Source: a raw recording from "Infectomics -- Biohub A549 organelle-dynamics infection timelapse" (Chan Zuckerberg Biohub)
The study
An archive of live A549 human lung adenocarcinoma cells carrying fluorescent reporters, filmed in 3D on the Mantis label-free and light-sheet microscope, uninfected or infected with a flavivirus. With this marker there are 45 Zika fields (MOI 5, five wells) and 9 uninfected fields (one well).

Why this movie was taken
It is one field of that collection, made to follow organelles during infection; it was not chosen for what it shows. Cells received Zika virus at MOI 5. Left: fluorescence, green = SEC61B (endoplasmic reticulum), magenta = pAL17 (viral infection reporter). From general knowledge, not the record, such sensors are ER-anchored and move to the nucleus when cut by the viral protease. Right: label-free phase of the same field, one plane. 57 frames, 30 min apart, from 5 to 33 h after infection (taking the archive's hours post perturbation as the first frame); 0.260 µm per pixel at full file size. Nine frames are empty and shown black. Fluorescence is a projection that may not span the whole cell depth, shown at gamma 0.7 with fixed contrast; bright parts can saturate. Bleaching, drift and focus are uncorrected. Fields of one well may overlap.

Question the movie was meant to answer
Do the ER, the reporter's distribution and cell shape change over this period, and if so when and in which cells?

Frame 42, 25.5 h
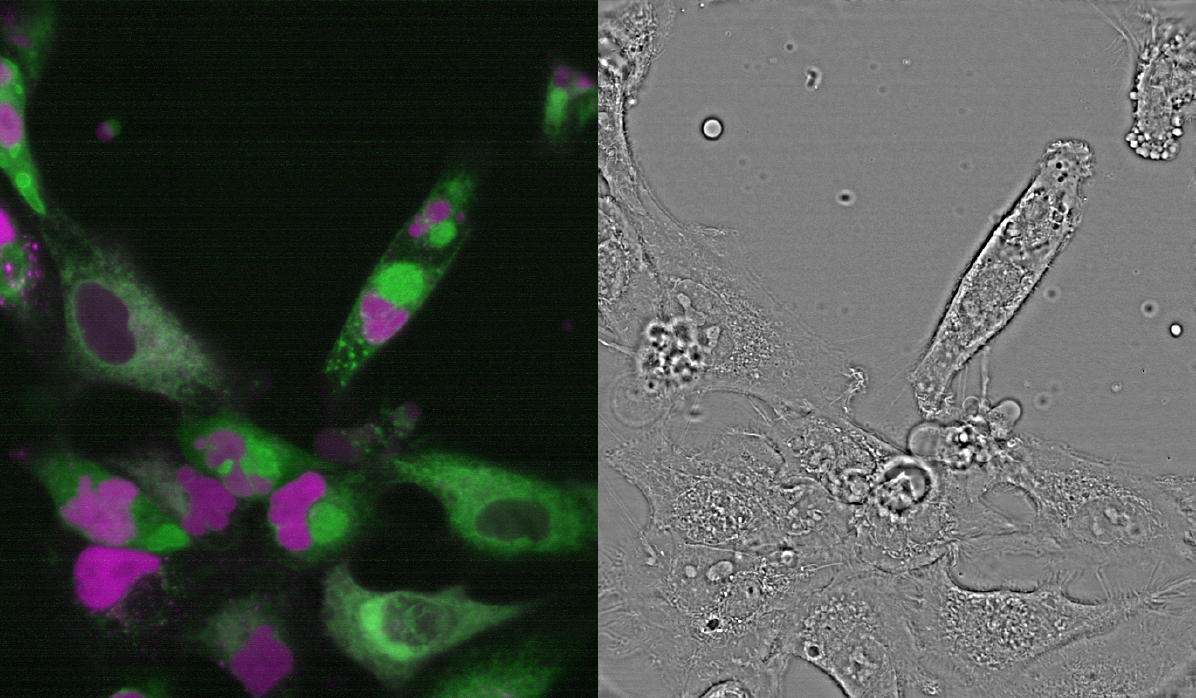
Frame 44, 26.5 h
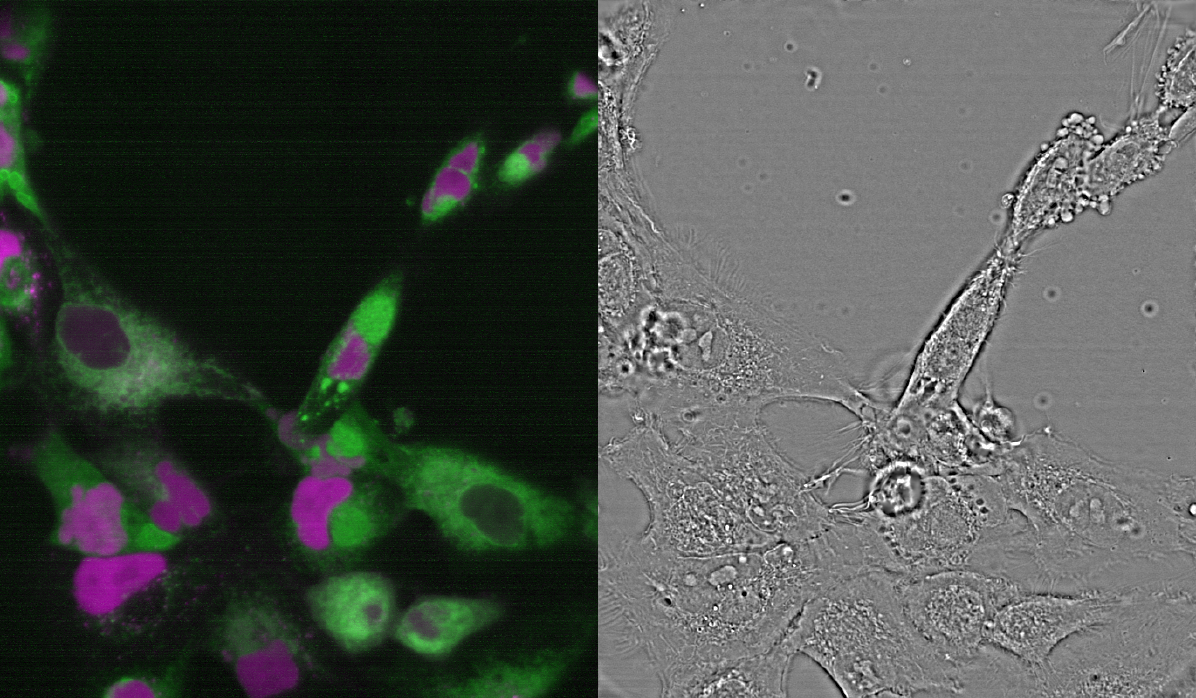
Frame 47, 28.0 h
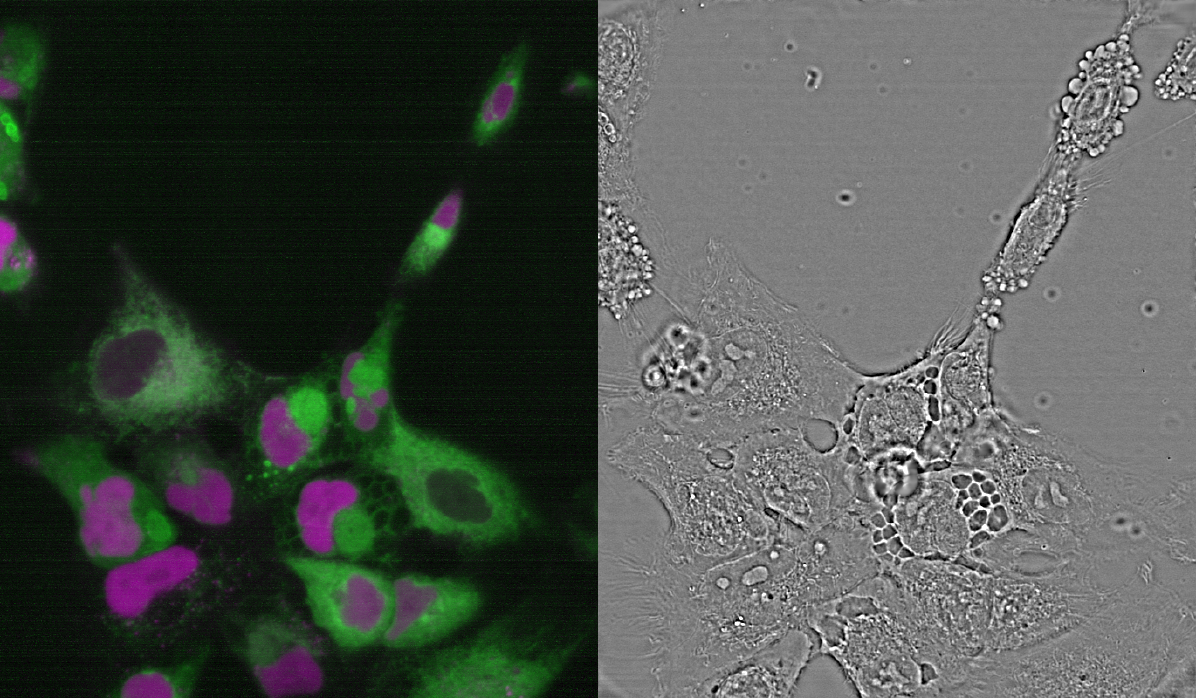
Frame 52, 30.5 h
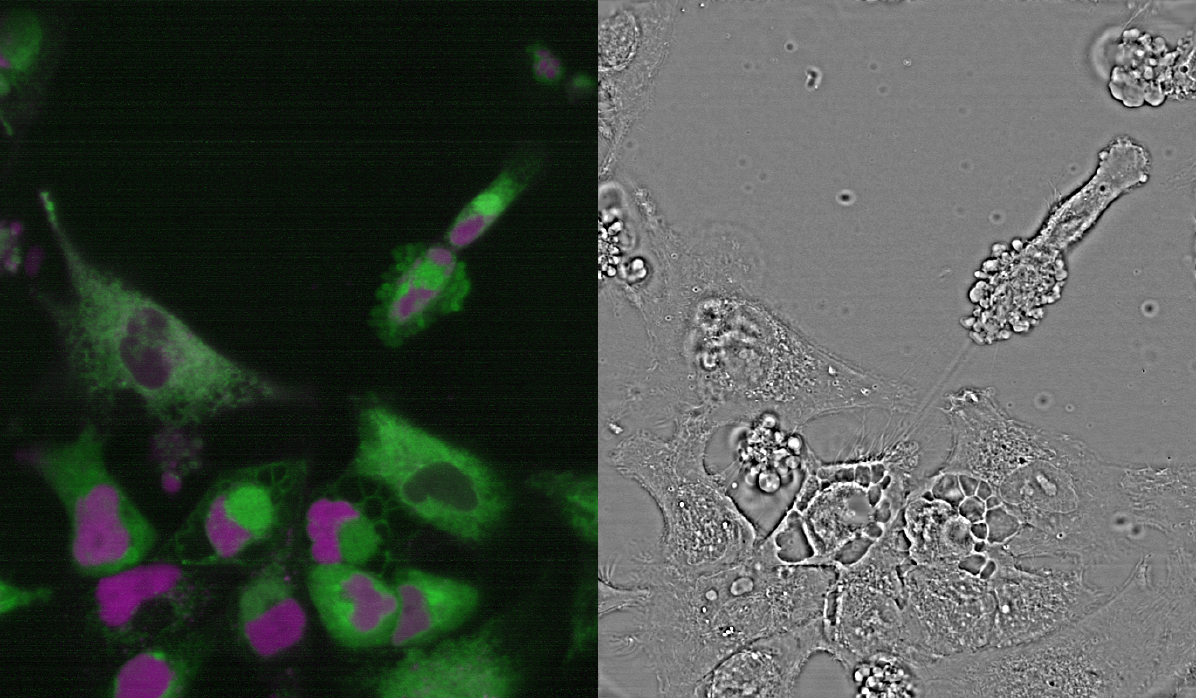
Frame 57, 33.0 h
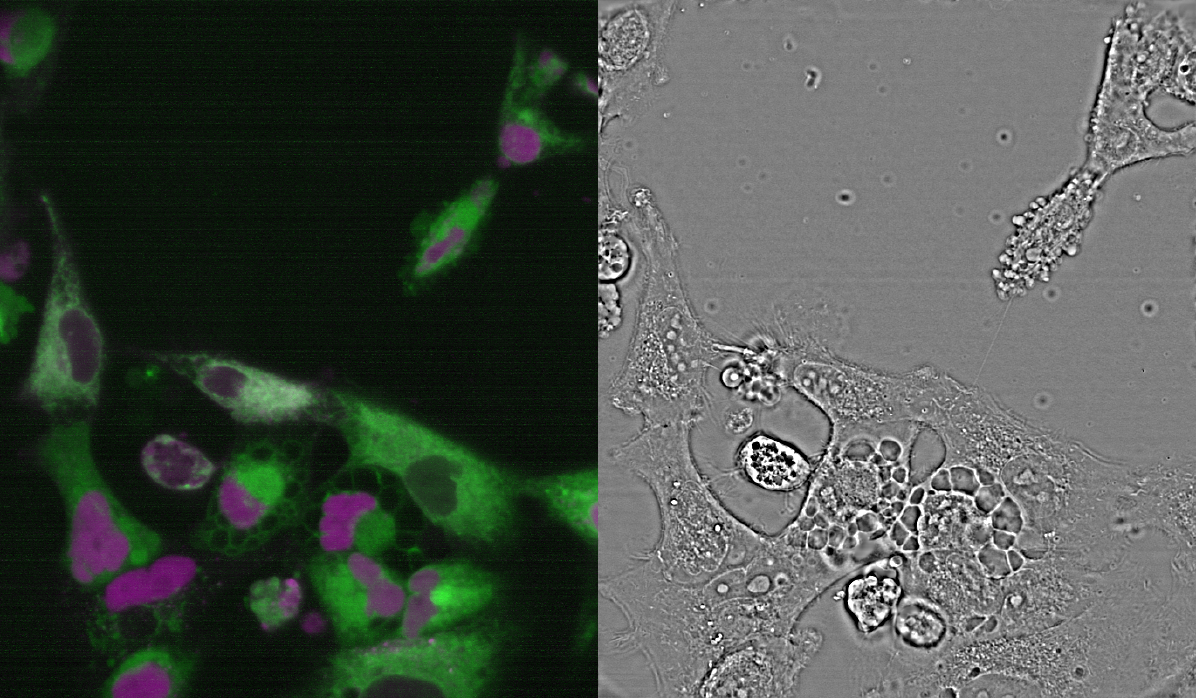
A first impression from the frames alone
A compact ER mass stays solid while the ER around it is reduced to thin strands between vacuoles. Seen: from 27 h large SEC61B-empty vacuoles crowd the periphery until SEC61B forms a honeycomb of strands. The dense, smooth-edged SEC61B mass beside the pAL17-filled nucleus keeps its size and evenness to 33 h, and both cells stay attached. Known: Zika can cause ER-derived vacuolation and gathers replication membranes beside the nucleus. Inference: either the mass is a distinct ER domain held together so that it cannot dilate, or the vacuoles are not ER and merely squeeze the loose ER. In both cases the two ER pools differ physically.

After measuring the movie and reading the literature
Dense ER mass persists while vacuoles fill periphery
In three Zika-infected lung cancer cells examined closely, large fluid-looking vacuoles crowded the outer cell, while a compact mass of endoplasmic reticulum beside the nucleus was still there six to seven hours later; the images cannot show whether the mass resists the vacuoles or simply lies out of their way.

Zika infection is known to gather ER beside the nucleus and, separately, to fill cells with vacuoles. Here both are seen in the same cells. The reader proposed that the gathered ER differs physically from the rest. The tests this needs (full-depth stack, luminal ER and fluid markers, NS3 or dsRNA stain, EM, FRAP) cannot be run on these files, and several measurements count against a mass that is simply unaffected.

What is seen: in 3 of 3 vacuolated cells examined, in 2 of 4 Zika wells, a compact SEC61B mass is still present 6-7 h after vacuoles appear. This is not a census. In A and in the B4 cell the mass clearly precedes the vacuoles; in B this was not verified. In A vacuoles appear at the rim between 26 and 27 h, apart from the mass, and grow. The centre of the mass stays even in A and B (CV 0.05-0.09) and radius stays near 5-6 um.

What goes against the reader: the mass of A swells around onset and dims by 58% from 22.5 to 33 h. The B4 mass dims by 36% and its CV rises from about 0.05 to 0.12, unless I mis-centred it. Phase shows vacuole-like profiles over the mass in A and B. Loose ER was already a fifth as bright as the mass beforehand, so it was rearranged rather than clearly lost. My sector variation was high before vacuoles too, so it does not prove voids.

Could processing have made this? Phase is a single plane and shows both mass and vacuoles, so neither is invented by projection. But projection could hide vacuoles above, below or inside the mass, and 'solid' therefore cannot be claimed. Bleaching is only weakly excluded.

Specificity: 139 strict mass detections in 28 infected frames against 4 in 14 control frames, repeated cells included, one control well, thresholds set after a first detector failed. Honeycombs were not seen in the frames viewed of B2, A4 or controls.

The likely explanation, inferred, is a main replication compartment, as in PMC10754076, remaining while paraptosis-like vacuolation fills the space around it. The two ER pools differ visibly in packing; a difference in physical resistance is untested. What is left as new is a live sequence of both events in a few A549 cells. Monel 2017, the key vacuolation paper, could not be read, so even that is unsettled.

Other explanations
These overlap, so the figures do not sum to 100%.
1. Vacuoles are not ER (endosomal, macropinosome-like or other fluid) and push loose ER aside: about 50%, compatible with the best explanation. For: rim start beside the lamella, fast onset (1 cell, A), decline in C by frame 57. Against: reviews call Zika vacuoles ER-derived; SEC61B lines each compartment, though squeezed ER would too. Missing test: dextran and luminal ER marker.
2. Dilated ER lumen, with the mass a domain that cannot dilate: about 20%. For: published ER origin; central evenness in A and B. Against: C becomes less even, vacuole-like profiles over A and B; no luminal marker. Missing test: luminal marker, EM, FRAP.
3. The mass is also vacuolated, hidden by projection: about 25%. For: phase profiles over A from frame 51 and B at 52-54, dimming of A, CV rise in C. Against: no green dip where the B profile lies. Missing test: full-depth stack.
4. The mass itself is a projection, bleaching or saturation artefact: under 5%. A matching plain round region is seen in single-plane phase and saturation is nearly nil. Bleaching is only weakly excluded as a cause of dimming.
5. A form of stress not due to infection: under 10%; not seen in the one control well.

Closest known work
NEAREST OPENED: PMC10754076 (passages read). Live super-resolution of an ER reporter in Zika-infected cells: ER clusters merge into perinuclear main replication compartments of 50-300 um2 while remaining ER becomes sparser. Same: compact perinuclear mass, sparse remainder. Left as new: large vacuoles filling the periphery around such a mass, live, in three A549 cells; the word search for vacuoles gave no matching passage there.
PMC7708840 (passages read): Sec61beta-GFP in Zika-infected U87, dense central crescent rich in dsRNA. Differs: fixed cells, no vacuole passage found.
PMC6971992 (passages read): review; time-lapse and EM of ER-derived vacuoles and paraptosis-like death, citing Monel 2017 (PMC5470047, not available). Monel could already show a spared perinuclear mass; this is the main gap.
PMC7508361 (passages read): vacuolation and vesicle packets in Zika-infected myoblasts by EM. Differs: no live ER.
PMC9640912 (passages read): dengue protease reporter with live ER; perinuclear ER signal rises with nuclear reporter. No vacuole passage found.
PMC13517270 (opened by search words): Zika NS3 and replication compartment; only references matched.
PMC8435300 (abstract only): deranged ER in Zika factories by EM tomography.

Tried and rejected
First mass detector: as many hits in controls as in infected fields; discarded. The stricter one was written after that failure, so its thresholds are post hoc; it also undercounts, giving 1 at frame 57 of B3 where masses of A and B are both visible, so its fall from 5 to 1 there is not read as loss of masses. Hole counting: up to 5 clustered holes in B3, none in B4 where they are visible. Sector CV as void control: failed, since it was already high before vacuoles. Threshold areas of A at frames 50-53 merged with a neighbour and were not used. B positions before frame 45 missed the cell. Sectors of B include background, so loose ER was judged in A only.

